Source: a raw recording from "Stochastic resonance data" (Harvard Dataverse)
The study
The authors combine perforated-patch current clamp with calcium imaging in isolated rabbit sinoatrial node (heart pacemaker) cells, injecting sine-wave or noise currents of different amplitudes to examine whether stochastic resonance plays a role in these cells.

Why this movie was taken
It is one of forty recordings made to compare each cell before and during injected noise; some may be repeat trials on one cell. Left: calcium indicator fluorescence (dye not recorded), grey, fixed contrast. Right: the same field as smoothed dF/F, black 0 to white 2.13, relative to each pixel's slowly varying 25th percentile; movement or focus shifts also show. There are 500 frames of 40 ms, 0 to 20 s, each averaging 4 camera frames, binned 2x2. No current noise is applied for 0-10 s (frames 1-250); 50 pA white-noise current is injected through the patch pipette for 10-20 s (frames 251-500). Frame rate and stimulus timing are assumed, because this recording has no voltage trace. No drug is listed. Pixel size is unknown, and the depositors may have filtered the stack in time. Other cells or debris may be in view; straight steps or a fine grid are probably camera artefacts.

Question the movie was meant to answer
What calcium activity, if any, does the cell show before the noise, and does its occurrence, timing or spatial extent differ during the noise?

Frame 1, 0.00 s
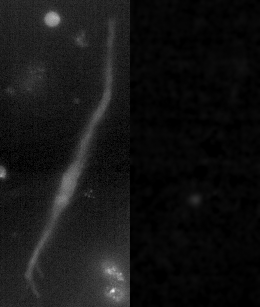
The subject is a single isolated rabbit sinoatrial node cell, a long, thin spindle with a swollen central body, probably housing the nucleus, and one process that forks near its tip. In pacemaker cells generally, HCN, calcium and other membrane currents slowly depolarize the cell between beats. The sarcoplasmic reticulum adds to this through ryanodine receptors, whose local calcium releases drive inward current through the sodium-calcium exchanger. When threshold is reached, L-type channels open and calcium rises along the whole cell, before SERCA and the exchanger clear it. The experiment asks whether random current, by jostling the membrane potential, can lift a weak or silent pacemaker to threshold; noise is due only at about 10 s.

At this moment the cell is not in a whole-cell transient: indicator fluorescence is modest along its length and dF/F is near zero almost everywhere. One small spot at the forked-process end of the central body stands above baseline, coinciding with a slightly brighter patch of dye. This is probably a local release from the sarcoplasmic reticulum, so the store seems loaded and its release channels active while the rest of the cell stays quiet. One frame cannot show whether the cell is between beats or dormant.

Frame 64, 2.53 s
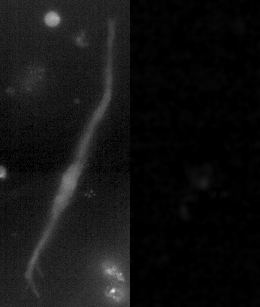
The cell's sarcoplasmic reticulum keeps releasing calcium locally, and two of these events are followed by a very weak rise along most of the cell; no strong whole-cell transient occurs. Release shifts between sites: the forked-process end of the body at 0 s, a site toward its unforked-process end at about 0.2 s, the start of the forked process at 0.4–0.5 s, the forked-process half again at 0.8 s, and most strongly the unforked-process end at about 1.7 s. At 2.2 s the focus lies in the inner unforked process, and by 2.5 s two weak patches lie in the body and where the forked process begins. The cell outline stays still, so movement is an unlikely cause.

Clusters of ryanodine receptors are probably firing, refilling through SERCA and firing again, loosely independently. At 0.8 and 1.7–1.9 s calcium also rises by a few per cent into both processes, within about 0.1–0.2 s of the body release. Several clusters may be recruited together, or a small depolarization may open some L-type channels; without voltage these cannot be told apart. The store is active without noise.

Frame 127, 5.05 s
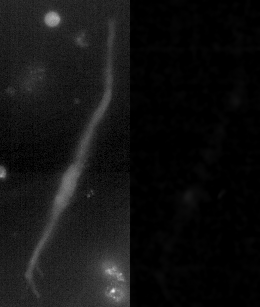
The cell is still releasing calcium in small events before the noise, and one site dominates. Toward the unforked-process end of the body, close to the place active at 1.7 and 2.5 s, calcium rises at about 2.9 s, strongly at 3.7 s and again at 4.7 s. A ryanodine receptor cluster there probably fires repeatedly as its store refills. Weaker foci appear at the forked-process end of the body at about 2.8 and 3.2 s. No strong whole-cell transient occurs.

Some rises are broader. At 3.7–3.8 s the release at the repeated site is accompanied by a faint rise into the unforked process. At about 4.9 s, some 0.2 s after the 4.7 s release, calcium rises by roughly 5–10% almost evenly from the unforked process through the body and into the forked process, then fades by 5.05 s to a weak focus at the body's forked-process end and faint patches in the unforked process. Near-simultaneous recruitment of many clusters could do this, as could a small depolarization that does not reach threshold. The unmoving outline argues against contraction causing these signals.

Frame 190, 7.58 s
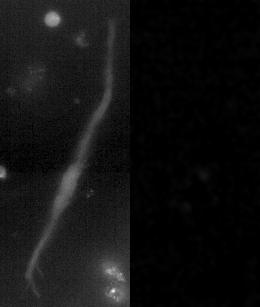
The cell's calcium release stays weak and becomes sparser, with foci in the unforked process as well as in the body. A faint, patchy rise at about 5.3–5.4 s touches the body and unforked process. At about 5.9 s separate weak foci stand out in that process, one just body-side of its bend and one closer to the body. The cell is almost quiet at 6.3 s. The clearest event comes at 6.5 s, at the same site toward the body's unforked-process end that fired at 3.7 and 4.7 s, but smaller. Faint foci then return to the process near the bend at about 7.1 s, and by 7.6 s the clearest ones lie at the two ends of the body.

This patchiness favours several ryanodine receptor clusters, fed by loaded sarcoplasmic reticulum, firing mostly independently: no front can be followed from one to the next. No strong whole-cell transient occurs, so any exchanger current from these releases has not triggered one. The lower amplitude could mean a less loaded store or release channels that open less often; the movie cannot say which.

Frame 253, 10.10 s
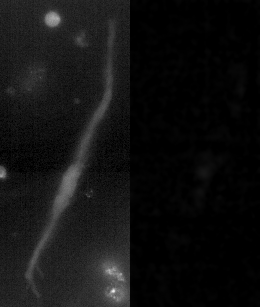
The cell finishes its no-noise period still releasing calcium weakly and locally. The recurrent site toward the body's unforked-process end fires at about 7.6 s and again, as the brightest focus of this stretch, at 9.5 s. A ryanodine receptor cluster there probably reloads and fires repeatedly, here almost 2 s apart. Between these, at about 8.3–8.4 s, a broader, faint rise runs from the start of the forked process through the body into the unforked process and is gone by 8.8 s, as if several clusters were active close together. The body is patchily raised again at 9.7 s.

At 10.1 s calcium is highest where the body meets the unforked process, with fainter signal along the body and at the bend; it was at baseline 40 ms earlier. The noise has nominally run for only about 0.1 s, and this local rise resembles earlier ones, so it cannot be credited to the injected current. The baseline is therefore active, with no strong whole-cell transient in 10 s.

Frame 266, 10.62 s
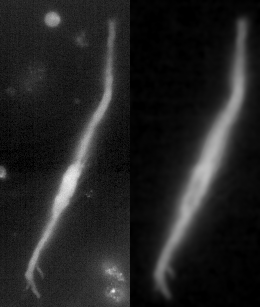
The cell produces its first whole-cell calcium transient about 0.6 s into the nominal noise, after a much weaker cell-wide rise. By 10.14 s, within 40 ms of the focus at the body's junction with the unforked process, calcium rises by roughly 5–15% from the tip of the unforked process into the forked process, and fades by about 10.3 s. It is only a few per cent of the size of the transient that follows. It is the most uniform weak rise so far and may be a small depolarization by the injected current that fell short of threshold, although similar, fainter rises occurred before noise.

The cell is then quiet. At 10.58 s calcium begins to rise everywhere at once, and by 10.62 s it is high along the full length. Diffusion or a typical slow wave could not cover this distance so fast; an action potential probably opened L-type channels along the membrane and triggered ryanodine receptors nearly everywhere. The core of the body starts slightly behind its rim, as a nucleus would. No build-up of local release leads into the upstroke, which fits injected current reaching threshold, but a spontaneous beat remains possible.

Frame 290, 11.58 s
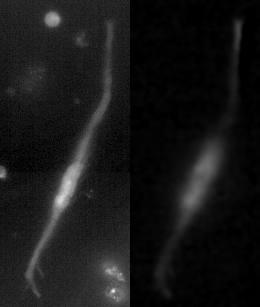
The cell does not simply clear its whole-cell transient: calcium stays raised for about 0.9 s, because a second release follows in the middle of the cell. After the first peak the body and unforked process fall slowly, while the forked process goes on rising to about 11.0 s. From about 11.18 s calcium climbs again at several places in the body and in the nearest part of the unforked process. At 11.38–11.42 s the body is brighter than in the first peak, while the outer unforked process and the forks are already falling steeply. By 11.58 s the body has lost most of this rise.

A single synchronous action-potential transient would not produce this order. Ryanodine receptors in the body probably released again from a store that stayed or became reloaded, perhaps helped by prolonged depolarization; patches light up almost together, and no single front links them. SERCA and the exchanger probably drive the rapid fall. The unforked process shifts slightly sideways and shortens a little, perhaps from contraction, so its thin residual signal may partly be movement.

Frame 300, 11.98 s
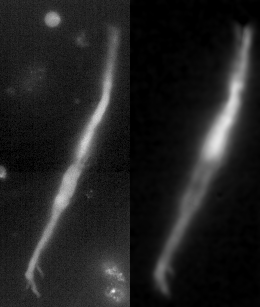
The cell's sarcoplasmic reticulum now starts two separate propagating releases, and a whole-cell rise follows. After the previous calcium signal fades, a spot lights up in the forked process near the body at 11.70 s, and a second appears just body-side of the bend in the unforked process by 11.78 s. Both lengthen through 11.90 s while most of the body stays dark, as expected if ryanodine receptors recruit their neighbours. The processes emptied of calcium before the body did, so their release sites had probably recovered first.

Between 11.90 and 11.98 s, calcium rises through the body, forks and outer unforked process, too fast for the creeping fronts. An action potential is likely. Unlike at 10.62 s, local release clearly precedes it, so exchanger current may have joined the injected noise in reaching threshold, though voltage is unknown. The unforked process shortens and swings sideways, probably contraction, which distorts dF/F near its tip.

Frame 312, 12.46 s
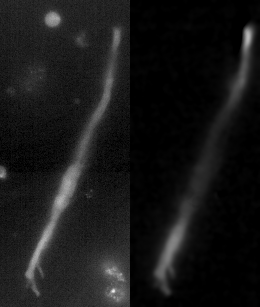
The cell completes its second whole-cell calcium transient during the noise and then clears it unevenly. At 11.98 s a sharp step still separates high calcium in the inner unforked process from the dimmer body; by 12.06 s most of the body has caught up, probably as its own ryanodine receptors release or a wave crosses the junction. The half of the forked process nearest the body had released first, and by 11.98 s it has dropped to about half its 11.86 s level. It then rises again until about 12.4 s and stays below its first peak, as expected if its store had partly discharged or its channels were still recovering. The forks beyond it rise for the first time and hold for as long.

Clearance begins in the inner unforked process by about 12.2 s, then empties the body, which is low by 12.46 s while the forked process remains raised. SERCA and the exchanger probably drive this fall. Thinness alone cannot explain the order, since the thin forked process clears late, so prolonged release there is likely.

The unforked process shortens most at about 12.2 s and re-extends as calcium falls, supporting contraction and relaxation. Its persistently high tip signal is therefore partly movement.

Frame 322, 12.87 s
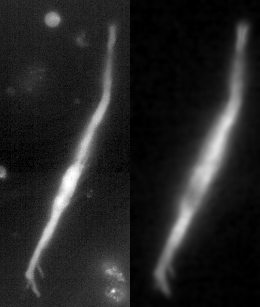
The cell clears its second transient by about 12.6 s, then starts a third whole-cell rise from a calcium wave in the body. At 12.63–12.67 s a crescent of release appears toward the body's forked-process end. By 12.79 s it fills most of the body and has advanced both ways with sharp edges, already entering the start of the forked process; the rest of that process and the whole unforked process stay near baseline. The leading edge toward the unforked process is notched, with calcium further ahead along the cell's sides than in its core, probably because ryanodine receptors lie near the membrane or the nucleus obstructs the core.

Between 12.79 and 12.87 s calcium jumps through the rest of the cell, far outrunning that wave. An action potential probably fired, perhaps helped by exchanger current from the wave as well as the noise; voltage is unknown. The processes led last time after clearing first. Now the body leads while the late-clearing forks do not, which supports local recovery influencing where release starts, though the early-clearing inner unforked process stayed quiet.

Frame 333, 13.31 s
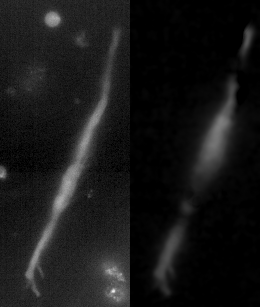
The cell carries its third calcium transient to a peak and clears most of it within about 0.4 s, with the size and timing of the rise differing by region. From 12.95 to 13.07 s the processes rise relatively more than the body, in the inner unforked process and in the part of the forked process nearest the body alike. Rest cannot be the sole reason, since the first had cleared early and the second late. Dim resting dye in thin processes makes such ratios approximate. The forked-process end of the body, where the wave began, falls first, by about 13.07 s, as expected if its store had already discharged.

The steep fall comes at about 13.2 s in the body, inner unforked process and forked process within some 40 ms. Such a common end suggests that repolarization stopped release along the cell, leaving SERCA and the exchanger to remove calcium. At 13.31 s one small spot at the body's forked-process end brightens slightly while its neighbours still fall, so new local release is probably starting there.

The unforked process shortens and straightens as calcium peaks, indicating contraction; its isolated tip signal and the dark gap beside it are probably movement.

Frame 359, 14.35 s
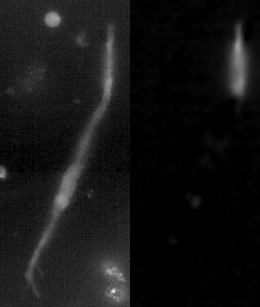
The cell follows its third transient with a strong release confined to the body, then goes quiet before a new wave starts beyond the bend of the unforked process. The small spot seen at 13.31 s grows into this release: by 13.47 s the surrounding body is bright while both processes keep falling. That end of the body had discharged and cleared first, so its sarcoplasmic reticulum had probably recovered first. The signal reaches only the start of the forked process before fading by 13.83 s. Neighbouring stores were probably still refractory, and a large local release under noise evidently did not guarantee an action potential.

After near-silence at 13.99 s, a focus appears at the bend at 14.19 s. By 14.35 s release fills most of the outer process, and dye brightening there argues against movement alone. The inner process stays nearly dark, while small foci in the body and forked process suggest other ryanodine receptor clusters are becoming active too.

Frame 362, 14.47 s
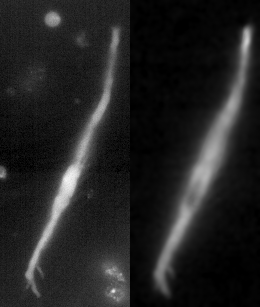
The cell fires its fourth whole-cell calcium transient of the noise period, after a local release in the outer unforked process. At 14.39 s that release still ends sharply at the bend, yet calcium already rises in the inner process, body and forked process, and by 14.47 s it is high throughout. The stalled edge cannot have carried calcium that far, so an action potential is likely, perhaps aided by exchanger current from the outer-process release as well as by noise.

The rise begins patchily, strongest near the weak foci seen at 14.35 s, while the stretch just body-side of the bend lags. Ryanodine receptor clusters there were probably primed and answered the depolarization first. An oval in the body's core remains dimmer as its rim brightens, strengthening the earlier suggestion of a nucleus filling late.

The unforked process swings sideways and shortens slightly, probably contracting, so its bright tip is partly movement. Onsets about 0.9 to 1.6 s apart indicate irregular beating.

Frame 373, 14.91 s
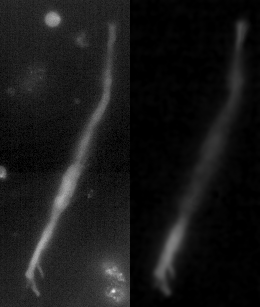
The cell carries its fourth calcium transient to a peak at about 14.55 s, then clears it in two steps: a slow decline to about 14.8 s and a steep fall from 14.83 s that is nearly simultaneous through the body and both processes. Release, or the depolarization supporting it, probably continued weakly until the membrane repolarized, after which SERCA and the exchanger outpaced it.

The dim oval in the body's core has mostly filled by 14.55 s. By 14.91 s it is slightly brighter than the rim around it, so it both fills and clears late. Heart cell nuclei elsewhere show such delayed, slower transients [PMC10705675], which strengthens the nuclear reading.

The forked process rises most, stays high to about 14.67 s and is still clearly raised at the end. It largely escaped the body release at 13.47 s, so its store may have been fuller. The inner unforked process was similarly rested but rose less, so rest alone does not explain the difference; release there may be weaker or removal faster.

The outer unforked process, which released first, peaks and dims first, suggesting partial depletion. As calcium falls it re-extends, indicating relaxation; movement inflates its residual tip signal.

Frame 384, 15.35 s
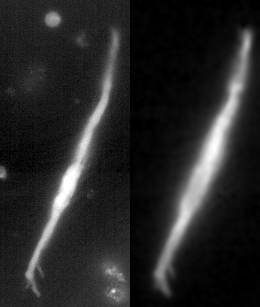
The cell clears its fourth transient almost to baseline by about 15.07 s, then builds local releases into its fifth whole-cell rise under noise. A mid-body focus flickers at 15.07 s; the brightest foci then lie at the body's junction with the unforked process at 15.11 s and in the inner unforked process at 15.15–15.19 s. By 15.27 s three strong, separate patches have grown, one in the forked-process half of the body and two in the inner process, with dimmer gaps between them. Their separation favours several ryanodine receptor clusters recruiting local neighbours over a continuous wave, although the stepwise order from body to process allows one site to have set off the next.

The outer unforked and forked processes stay near baseline until calcium begins to rise along the whole cell at 15.31 s, and it is high everywhere by 15.35 s, faster than these patches could spread. An action potential is likely, with exchanger current from several simultaneous releases perhaps assisting the noise; voltage is unknown. All regions, including the late-clearing forked process, have by then reached at least about four-fifths of their peaks, so none was prevented from responding. The unforked process shortens, indicating contraction, so its tip signal is partly movement.

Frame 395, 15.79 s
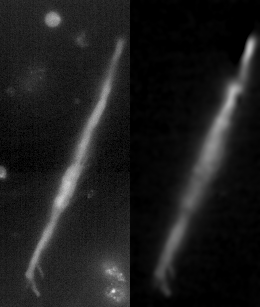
The cell carries its fifth calcium transient to a broad peak from about 15.43 to 15.59 s, and by 15.79 s calcium has fallen to roughly half or less but remains moderately raised. The inner unforked process reaches the top of the dF/F scale, although it had already released calcium before the whole-cell rise; those early releases therefore did not empty its sarcoplasmic reticulum. The forked process near the body also climbs strongly and, allowing for its dim resting dye, rises relatively as much. The exact ranking is uncertain because the scale clips, so it says little about regional store load.

The forked-process end of the body starts to fall first, by about 15.63 s, while the inner unforked process holds its plateau. The steepest fall then comes at about 15.7 s in every region within some 40 ms. A shared end of this kind points to repolarization closing L-type channels along the cell, after which SERCA and the exchanger overtake fading release.

The unforked process shortens more than in any earlier transient, most at about 15.63 s, and has only partly re-extended, so contraction outlasts the calcium peak and movement inflates the tip signal.

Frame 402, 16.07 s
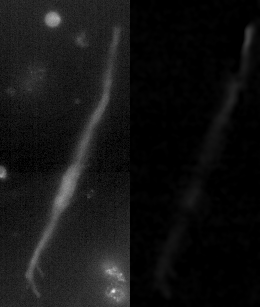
The cell finishes clearing its fifth calcium transient and relaxes, with no new whole-cell rise. Calcium falls together in the body, inner unforked process and forked process, steeply at first and then more slowly, to a faint remnant by 16.07 s. SERCA and the exchanger probably remove calcium quickly while it is high and more slowly as it nears baseline. This smooth, nearly synchronous fall contrasts with the regional re-release after the first and third transients, so most ryanodine receptor clusters are probably refractory or their stores still refilling.

The last clear remnant in the body is a small oval in its core, toward the forked-process end, where calcium also rose late in the fourth transient. It declines steadily rather than flaring, staying about twice as bright as the body on either side. Late filling and late emptying in the same oval point to the nucleus, which in other heart cells has a delayed and slower calcium transient [PMC10705675], rather than to new release.

The unforked process re-extends and its bend returns as calcium falls, indicating relaxation. Its tip keeps the strongest signal, probably mostly from displacement that remains.

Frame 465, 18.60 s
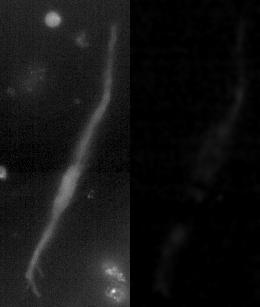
The cell makes no full whole-cell transient for about 3 s although the noise is nominally on, but it is not silent: releases come in weakening bouts. At 16.31 s a focus appears in the forked-process half of the body and grows into a wave that fills the body and enters the forked process. At 16.51 s, as this wave nears its peak, calcium also rises weakly and almost together in the inner unforked process, outer process and forks, to far below earlier whole-cell peaks. Exchanger current from the wave, with noise, may have given a small depolarization that failed to trigger a full response.

Calcium is back to baseline by about 17.0 s. At 17.39–17.52 s several body foci merge in a smaller release, again with a faint rise beyond it. At 18.04–18.16 s a patch in the inner unforked process, with foci in the body and forked process, is accompanied by a similar faint rise. From 18.36 s weak calcium persists along the unforked process, with one focus at the body's unforked-process end at 18.48 s.

Ryanodine receptors therefore keep firing, but local release and membrane excitation stay poorly coupled; incompletely refilled stores or reduced excitability may explain it. Noise does not pace the cell steadily.

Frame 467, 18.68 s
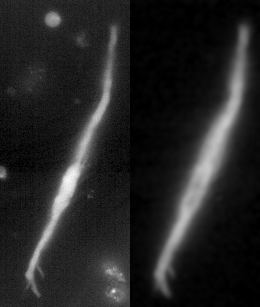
The cell ends its pause with a whole-cell calcium transient that rises almost evenly along its length. At 18.60 s only weak patches are present. By 18.64 s calcium is moderately raised from the tip of the unforked process to both forks, and by 18.68 s it is high throughout, with no travelling front. An action potential probably opened L-type channels along the membrane, which triggered ryanodine receptors nearly everywhere.

The second to fifth onsets began from strong local releases or waves; this one, like the first, follows only weak activity. The last whole-cell rise began 3.3 s earlier and the last strong body wave about 2 s earlier, so stores and release channels probably had time to recover more uniformly. Noise may have supplied the final depolarization, but a spontaneous beat remains possible without voltage.

The body's core again lags behind its rim at 18.64 s and is filling by 18.68 s, further supporting a nucleus there. The outline has barely moved, so most of the calcium rise precedes visible contraction, and the tip signal is largely real this time.

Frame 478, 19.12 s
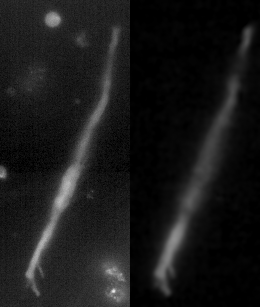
The cell carries this rested transient to a peak at about 18.76–18.84 s, then clears it without regional re-release. Both processes rise relatively more than the body, in the inner unforked process and in the forked process near the body alike, although the onset was almost even along the cell. The fifth transient showed the same contrast despite a different start, which suggests regional differences in ryanodine receptor release or store content, though dim resting dye in thin processes could exaggerate it.

The steepest fall comes between about 19.00 and 19.08 s from the inner process to the forks, so SERCA and the exchanger overtake release nearly everywhere at once, probably as the membrane repolarizes. The body and inner unforked process are low by 19.12 s. The forked process clears last, as after the second and fourth transients. The core of the body also stays brighter than its rim and both of its ends at 19.12 s, consistent with late emptying of the nucleus.

The unforked process shortens most at about 18.84–18.92 s, just after calcium peaks, then re-extends, indicating contraction and relaxation; its residual tip signal is partly movement.

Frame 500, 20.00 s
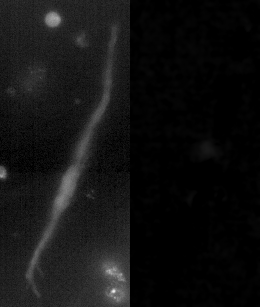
The cell clears its rested transient by about 19.4 s, the forked process and the oval core of the body last, and then its sarcoplasmic reticulum releases calcium strongly in the body alone. The faint core signal at 19.28 s is a steady decline, probably the nucleus emptying. New release begins at 19.40 s as a small focus toward the body's unforked-process end, which fades. At 19.52 s another starts in the forked-process half, beside the core and close to where the 16.31 s wave began; it is bright with sharp edges by 19.56 s, peaks at about 19.64 s and lengthens into the start of the forked process before fading. It resembles the 13.47 s event: ryanodine receptors there probably recover early, but the release stalls without a whole-cell response.

At 20.0 s the cell is almost silent, with a faint patch in the inner unforked process near the body. Overall, activity before noise was weak, mostly local, with a few faint cell-wide rises; during it, six irregular whole-cell transients occurred, often after stronger releases. Noise probably helped, but spontaneous change remains possible, and one noise level cannot demonstrate stochastic resonance.

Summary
This sinoatrial node cell combines two linked processes: ryanodine receptors release calcium locally from the sarcoplasmic reticulum, and membrane excitation, inferred here without voltage, can trigger release along the whole cell. From 0 to 10 s the cell showed weak releases, most often at one site toward the body's unforked-process end. A few were followed by very faint rises along most of the cell (about 0.8, 1.8 and 4.9 s), but no strong transient occurred.

During the nominal noise, a faint cell-wide rise at 10.14 s was followed by six whole-cell transients, seen at about 10.62, 11.98, 12.87, 14.47, 15.35 and 18.68 s. The first and last followed weak activity. The middle four grew out of stronger local releases or waves, then outran them, as expected if an action potential intervened. The later transients ended almost together along most of the cell, probably on repolarization, and the unforked process shortened and re-extended with most of them.

Strong body releases at about 13.47 and 19.56 s stayed local, and a body wave at 16.3–16.6 s gave only a weak cell-wide rise. Smaller bouts at about 17.4, 18.1 and 18.5 s filled the pause before the last transient. An oval in the body's core usually filled or emptied late, as expected of a nucleus.

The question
The movie answers this partly. Before noise, activity was weak and mostly local (0.00, 2.53, 5.05, 7.58 and 10.10 s). During noise it was far larger, irregular and often cell-wide, with six whole-cell transients and visible contraction. No frame before noise contains such a transient. Small, disorganized local releases are also described in non-firing guinea-pig node cells [PMC8063038], so the cell may have been dormant.

Cause remains open: there is one trial, stimulus timing is assumed, voltage and a post-noise period are absent, and the 3.3 s between the last two onsets shows no steady pacing. Other recordings in the dataset differ: recording 577 was quiet, fired throughout 50 pA noise and fell back afterwards, which supports an effect, whereas recording 590 beat regularly before and during 25 pA noise. One noise amplitude cannot establish stochastic resonance.

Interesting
Rest may set how a transient starts. After weak activity, calcium rose almost evenly (10.62, 18.68 s); after shorter intervals, local releases led (11.98–15.35 s). Stores or ryanodine receptors may recover unevenly. Confidence is moderate, with few events. Paired voltage pulses at varied intervals, with store calcium imaging, would test this.

The dominant release site changed. Before noise it lay toward the body's unforked-process end (1.7, 3.7, 4.7, 6.5, 7.6, 9.5 s); during noise most body waves began in the forked-process half (12.67, 13.31, 16.31, 19.52 s), and two stalled there. That region may recover faster after a transient but be poorly coupled to its neighbours. The pattern is fairly clear, the cause is not. Mapping ryanodine receptors and SERCA after recording would help.

The unforked process kept a constant length before noise but remains about 2% of the cell's length shorter at 20.00 s, in steps left after contractions. It was still short at 17.8 s, when calcium fluorescence had returned close to its level before the first transient, so raised resting calcium is a weaker explanation than residual tension or altered adhesion. Confidence is low. A longer recovery, with and without a myosin inhibitor, could separate these.

